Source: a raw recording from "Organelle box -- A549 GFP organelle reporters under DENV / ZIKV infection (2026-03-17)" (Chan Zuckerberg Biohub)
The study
Live A549 human lung adenocarcinoma cells, each well carrying one GFP-tagged organelle marker (NPM1, H2BC21, ACTB, SLC3A2 or G3BP1), were imaged in 3D every 6 h on a spinning-disk confocal in two uninfected wells, a Dengue-virus well and a Zika-virus well. The collection allows organelle reporters and label-free cell appearance to be compared across these conditions.

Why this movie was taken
It is one uninfected control field, from well A3, of the ACTB set (18 control, 9 Dengue and 8 Zika fields). Left panel: GFP-tagged ACTB, a marker for the actin cytoskeleton, as a maximum projection that may not span the full cell depth, shown at gamma 0.7 with fixed contrast; the brightest parts can saturate. Right panel: label-free phase of the same field, one plane, reconstructed from brightfield. Scale 0.353 µm per pixel. Only 5 frames, at 0, 6, 12, 18 and 24 h after the first; filming began a few hours after virus was added to the infected wells. Cells can move, divide or detach unseen between frames. Bleaching, drift and focus are uncorrected. Fields of one well may overlap and are not independent replicates. Nobody chose this field for what it shows.

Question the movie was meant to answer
Without added virus, how do the number, shape and arrangement of the cells and their ACTB signal compare from frame to frame over 24 h, as a baseline for the infected wells?

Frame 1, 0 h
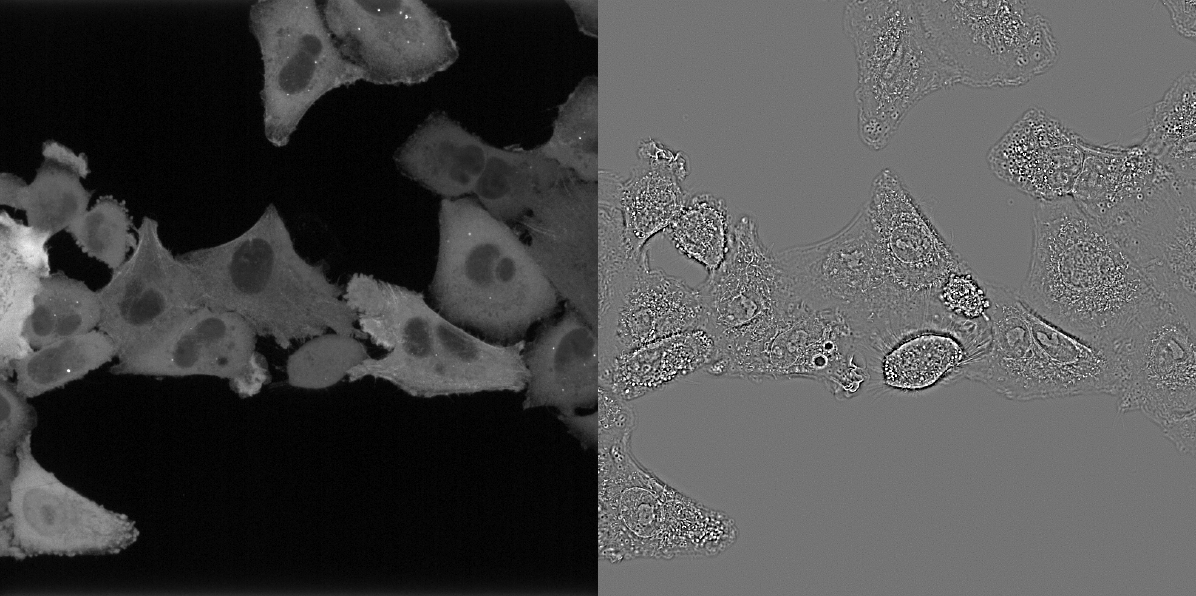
These A549 lung carcinoma cells are spread as loose islands covering about half the field, each carrying GFP-tagged beta-actin. Actin cycles between soluble monomers and filaments: polymerisation at the margin pushes out lamellipodia and ruffles, while myosin-loaded bundles pull against adhesions and set cell shape. The reporter shows both pools, so its diffuse cytoplasmic signal is probably largely monomer and unresolved short filaments. With no virus added, this field sets how much shape, number and actin arrangement drift over 24 h.

The cells look attached and active. ACTB is dim in most nuclei, several of which are lobed or paired, suggesting some binucleate cells. It is concentrated in ruffled margins, as on the cell capping the left-hand cluster and on a bright binucleate cell right of centre, and in fine filaments along the concave edges of the central cells, which run to pointed corners as expected of tension between adhesions. A neighbouring small cell has a knobbed border, either blebs or short protrusions. One oval cell has rounded up, with fibres radiating around it in phase and no dark nucleus in its smooth ACTB signal; it may be in mitosis, though loosened attachment is possible. ACTB brightness varies widely, the brightest cell being about three times typical but not saturated, probably reflecting unequal reporter levels as well as thickness. Beside the central large-nucleus cell, phase shows one spread cell without appreciable ACTB signal, so ACTB alone undercounts cells.

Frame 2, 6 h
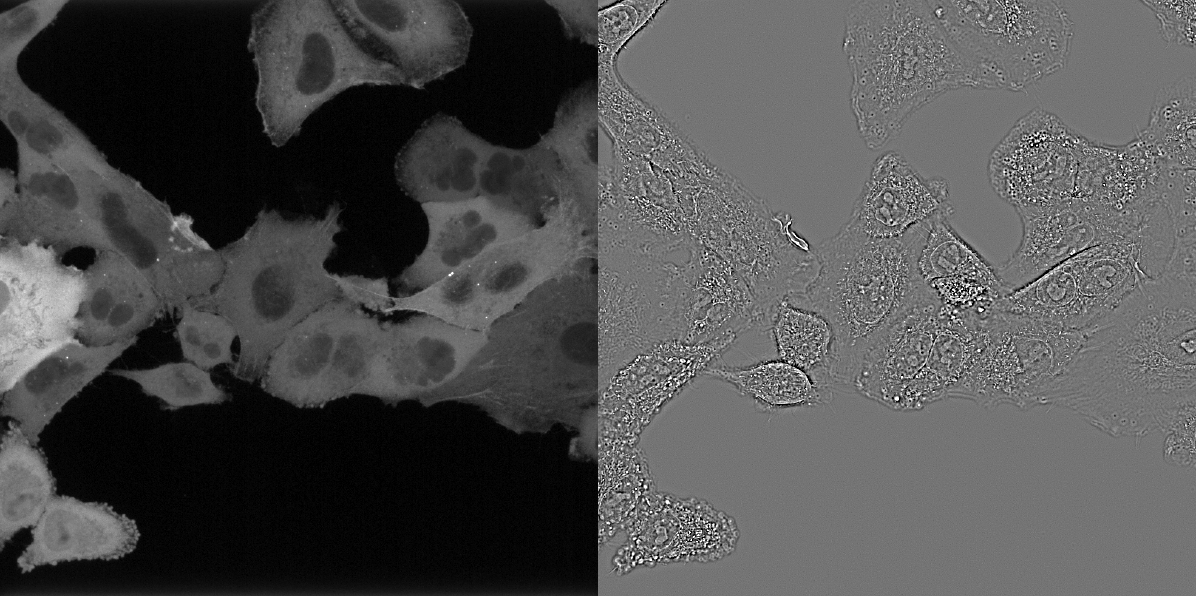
Without virus, the cells have rearranged extensively in 6 h, with spreading and migration closing gaps between islands. On the left, broad, flat cells now reach a large-nucleus central cell, probably the same one as before; their long outer edge is smooth except for an ACTB-rich ruffle, suggesting mostly tensioned cortex with local protrusion. The ruffle-capped and knobbed cells cannot be traced: they may have flattened or moved, while others entered the field. The bright binucleate cell has lost its broad ruffle and probably crawled about 25 µm into the right-hand island, drawing out a thin tail.

The oval rounded cell is gone. Two small compact cells lie to its left, and two closely apposed cells occupy its former place; either pair could be its daughters, but no division was captured. At lower left, a cell keeps its knobbed tip but the knobs now ring its border, and a second bright cell has appeared beside it, by entry or division. The brightest cell has flattened further into the field and its binucleate neighbour persists.

The ACTB-dark population has changed too. Two such cells now lie where phase showed one, linked by fine threads, with a granular clump lying against the lower one. That is compatible with division between frames, although one could have crawled in.

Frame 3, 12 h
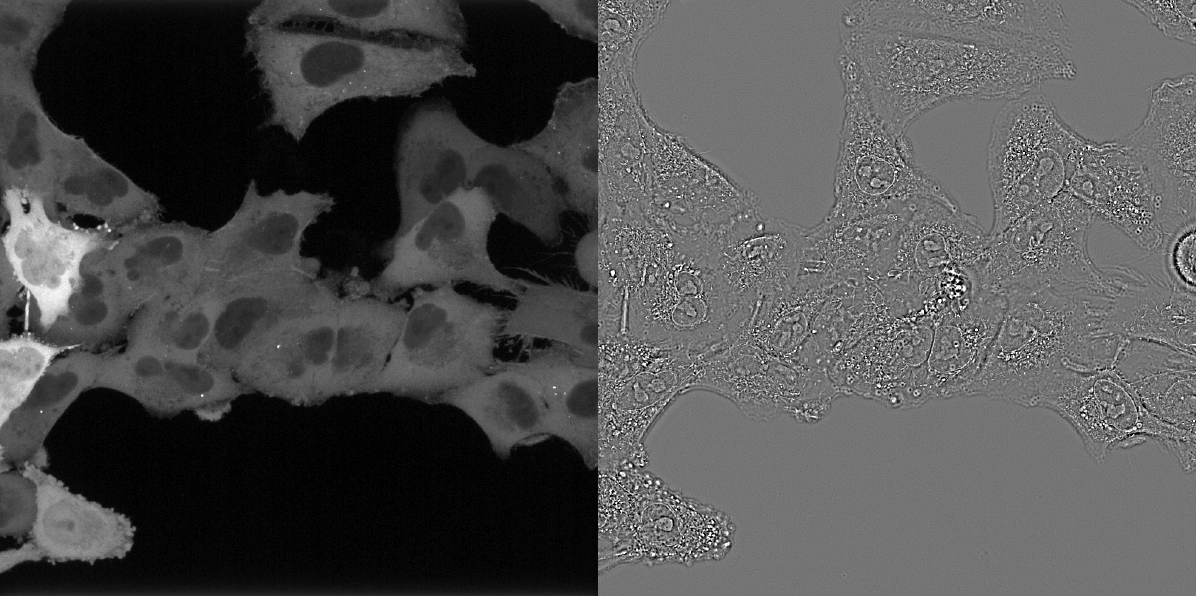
The uninfected cells have knitted the left and central islands into one continuous sheet, probably by spreading and crawling until neighbours met, although the open substrate shrank little overall. The two small cells at the gap are no longer recognisable. Broad, flat cells fill their place, so they probably spread, though cells may also have moved in. The former edge ruffle is gone and a small ACTB-rich one projects from the lower margin, fitting transient local protrusion. On the right, gaps have opened between cells fringed by fine spikes, probably retraction fibres.

Where the single brightest cell lay spread, two bright cells with interphase-looking nuclei are joined by a thin, straight ACTB-rich strand. They could be daughters, or a neighbour may have entered; the strand may be a retraction fibre or bridge. Their nuclei carry more ACTB signal than those of dim neighbours. One ACTB-dark cell has stretched to the upper pair and the other stays beside the granular clump, both visible only in phase. A round cell at the right edge may be mitotic or detaching. The central large-nucleus cell can no longer be identified confidently.

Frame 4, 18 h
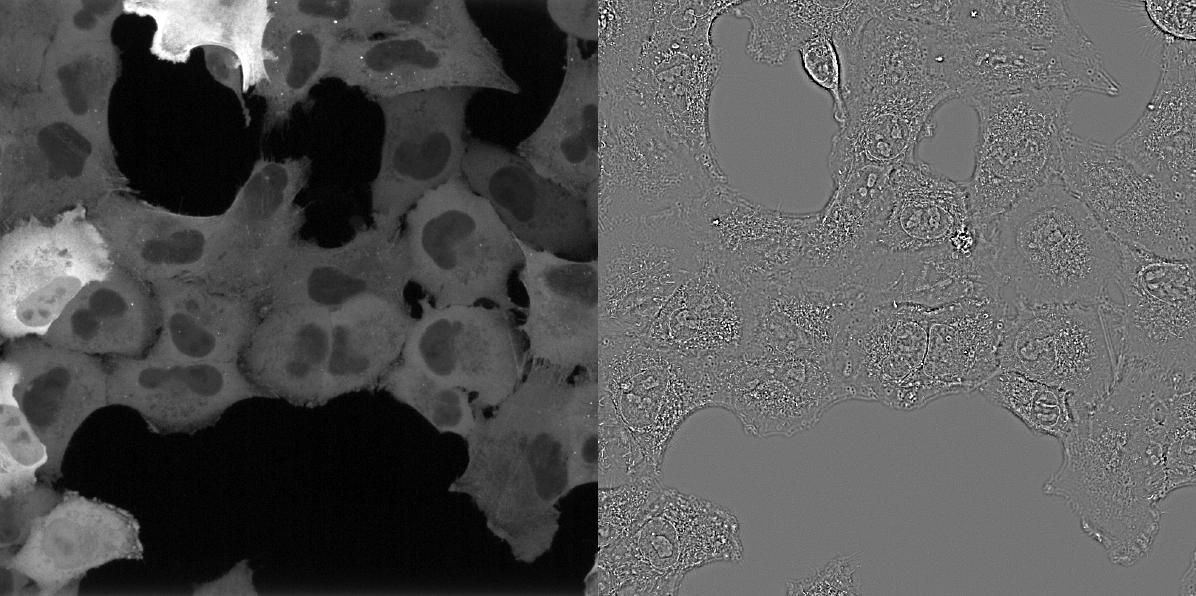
The uninfected cells keep closing ranks: the upper cells and the left-central sheet now enclose an oval gap, probably through continued spreading and crawling, with an ACTB-dark cell forming part of its right border. Open substrate has dropped from roughly two-fifths to a quarter of the field. A smooth, thin ACTB-rich rim lines the gap's concave lower edge, as expected of contractile cortex under tension. At lower right, a cell pushes a broad lamella into open substrate, while some gaps between its neighbours persist.

The strand joining the bright cells is gone, which does not settle whether it was a bridge or a retraction fibre. The upper cell, probably the same one, has spread into a ragged-edged fan. Its nucleus contains ACTB signal except in nucleolus-like spots, suggesting a real nuclear pool. Faint ACTB lines cross other nuclei, probably fibres above or below them.

A still brighter cell, the first large enough in signal to saturate, has entered from above, so brightness here partly tracks which cells are in the field. Phase still shows at least two ACTB-dark cells beside the smaller upper gap, the lower one with the granular clump. The round cell at the right edge is gone, fate unseen; another has rounded at the upper right corner, ringed by retraction fibres and with smooth ACTB signal and no dark nucleus in the part in view, so it may be mitotic.

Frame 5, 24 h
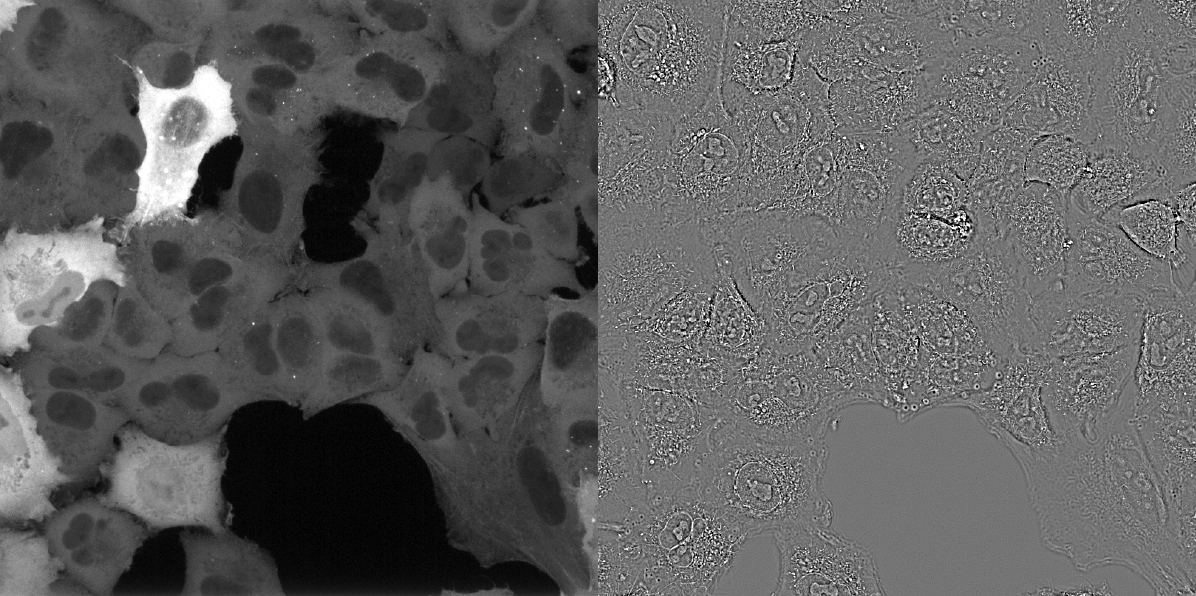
The uninfected cells have nearly closed their sheet, leaving about a tenth of the field open. A saturating cell, probably the one that entered from above, now bridges most of the former oval gap. Its lower end meets neighbours with a frayed, fibre-rich margin, while dim cells have filled in on both sides; the smooth, tensioned rim is gone. The small remaining upper areas dark for ACTB are occupied: phase shows four nuclei in them, two belonging to compact, closely apposed cells beside the granular clump, where one cell lay before. The lower gap is empty but smaller: a brighter cell has spread in at its left, and the lower-right cell has broadened, with long parallel ACTB fibres consistent with stress fibres.

Nuclei are more crowded, and compact pairs have appeared. Four nuclei now lie where two adjoining cells showed two main ones. Two wedge-shaped cells sit beside the bright fan-shaped cell, where one cell had a two-lobed nucleus. At upper right, two equally dim cells joined at a narrow junction replace one dim cell. All are compatible with division, though none was captured and cells may have moved in.

Across 24 h, loose islands became a near-confluent layer without general rounding or actin collapse. Virus comparisons should therefore account for rising density, variable ACTB levels and ACTB-dark cells.

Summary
Uninfected A549 cells turned loose islands into a nearly continuous layer, with open substrate falling from about half the field to a tenth, mostly after 12 h. Actin polymerisation probably drove protrusion at free margins, while myosin contraction tensioned their concave edges; the ACTB reporter shows actin in ruffles and fibres but not these mechanisms directly. At 0 h some cells had ruffled or knobbed margins, and one was rounded. By 6 h broad cells had closed gaps on the left and the rounded cell was gone, perhaps leaving two daughters. By 12 h the left and central islands had joined, while small gaps opened on the right with spikes like retraction fibres. At 18 h the sheet enclosed an oval opening with a smooth ACTB-rich rim. At 24 h a very bright cell and its dimmer neighbours occupied most of that opening, spreading cells had narrowed the lower gap, and several compact cell pairs stood where single cells had been. Growth probably combined spreading, immigration and division, but no division was caught, so their shares are unknown.

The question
This movie answers the question partly. Cell number clearly rose, from about 25 to about 50 counted by eye at 0 and 24 h, although field-edge traffic and ACTB-dark cells prevent an exact count. Shape changed from loosely spread, often pointed or ruffled cells (0–6 h) to closely packed ones (18–24 h); the few rounded cells were transient in this field. ACTB stayed largely diffuse and mostly low in nuclei, with changing local ruffles, edge rims and fibres, and long parallel fibres at lower right at 24 h. No general actin collapse appeared. The typical cellular signal was nearly steady, falling about a tenth, which bleaching could explain. Whole-field brightness is a poor baseline because the area of bright cells grew from about 2% to 9%. Two other control fields, one from each uninfected well, also filled in, but from different starting densities. These few untracked fields cannot give division rates or an infection effect.

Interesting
1. *ACTB-dark cells persist and may proliferate.* Phase shows one such cell at 0 h, two from 6 to 18 h, and four nuclei in ACTB-dark areas at 24 h, including a compact pair beside a granular clump that had lain against a single cell. They could be reporter-negative daughters or arrivals. Confidence is high that dark cells exist, moderate that at least one divided. Frequent imaging with a DNA dye, phalloidin and tag genotyping would separate lost or silenced reporter from low actin.

2. *Bright cells show nuclear ACTB.* From 12 h the nuclei of the brightest cells carry clear signal, with nucleolus-like dark spots. Their nuclear-to-cytoplasmic ratio, roughly 0.4–0.7, overlaps the 0.4–0.5 of ordinary cells, so nuclear signal may simply scale with reporter level; a moderately bright lower-left cell stands out with a nucleus nearly as bright as its cytoplasm at 0 h. Cytoplasm projected over the nucleus could contribute. Confidence is moderate. Single optical sections and blots for free GFP would test it.

3. *Lobed and paired nuclei are common throughout.* They could indicate binucleation after failed cytokinesis, lobulation, or overlapping neighbours. Confidence is high in the shapes, low in the cause. Lamin and membrane staining, DNA content and comparison with parental A549 cells would help, as would continuous imaging through mitosis.

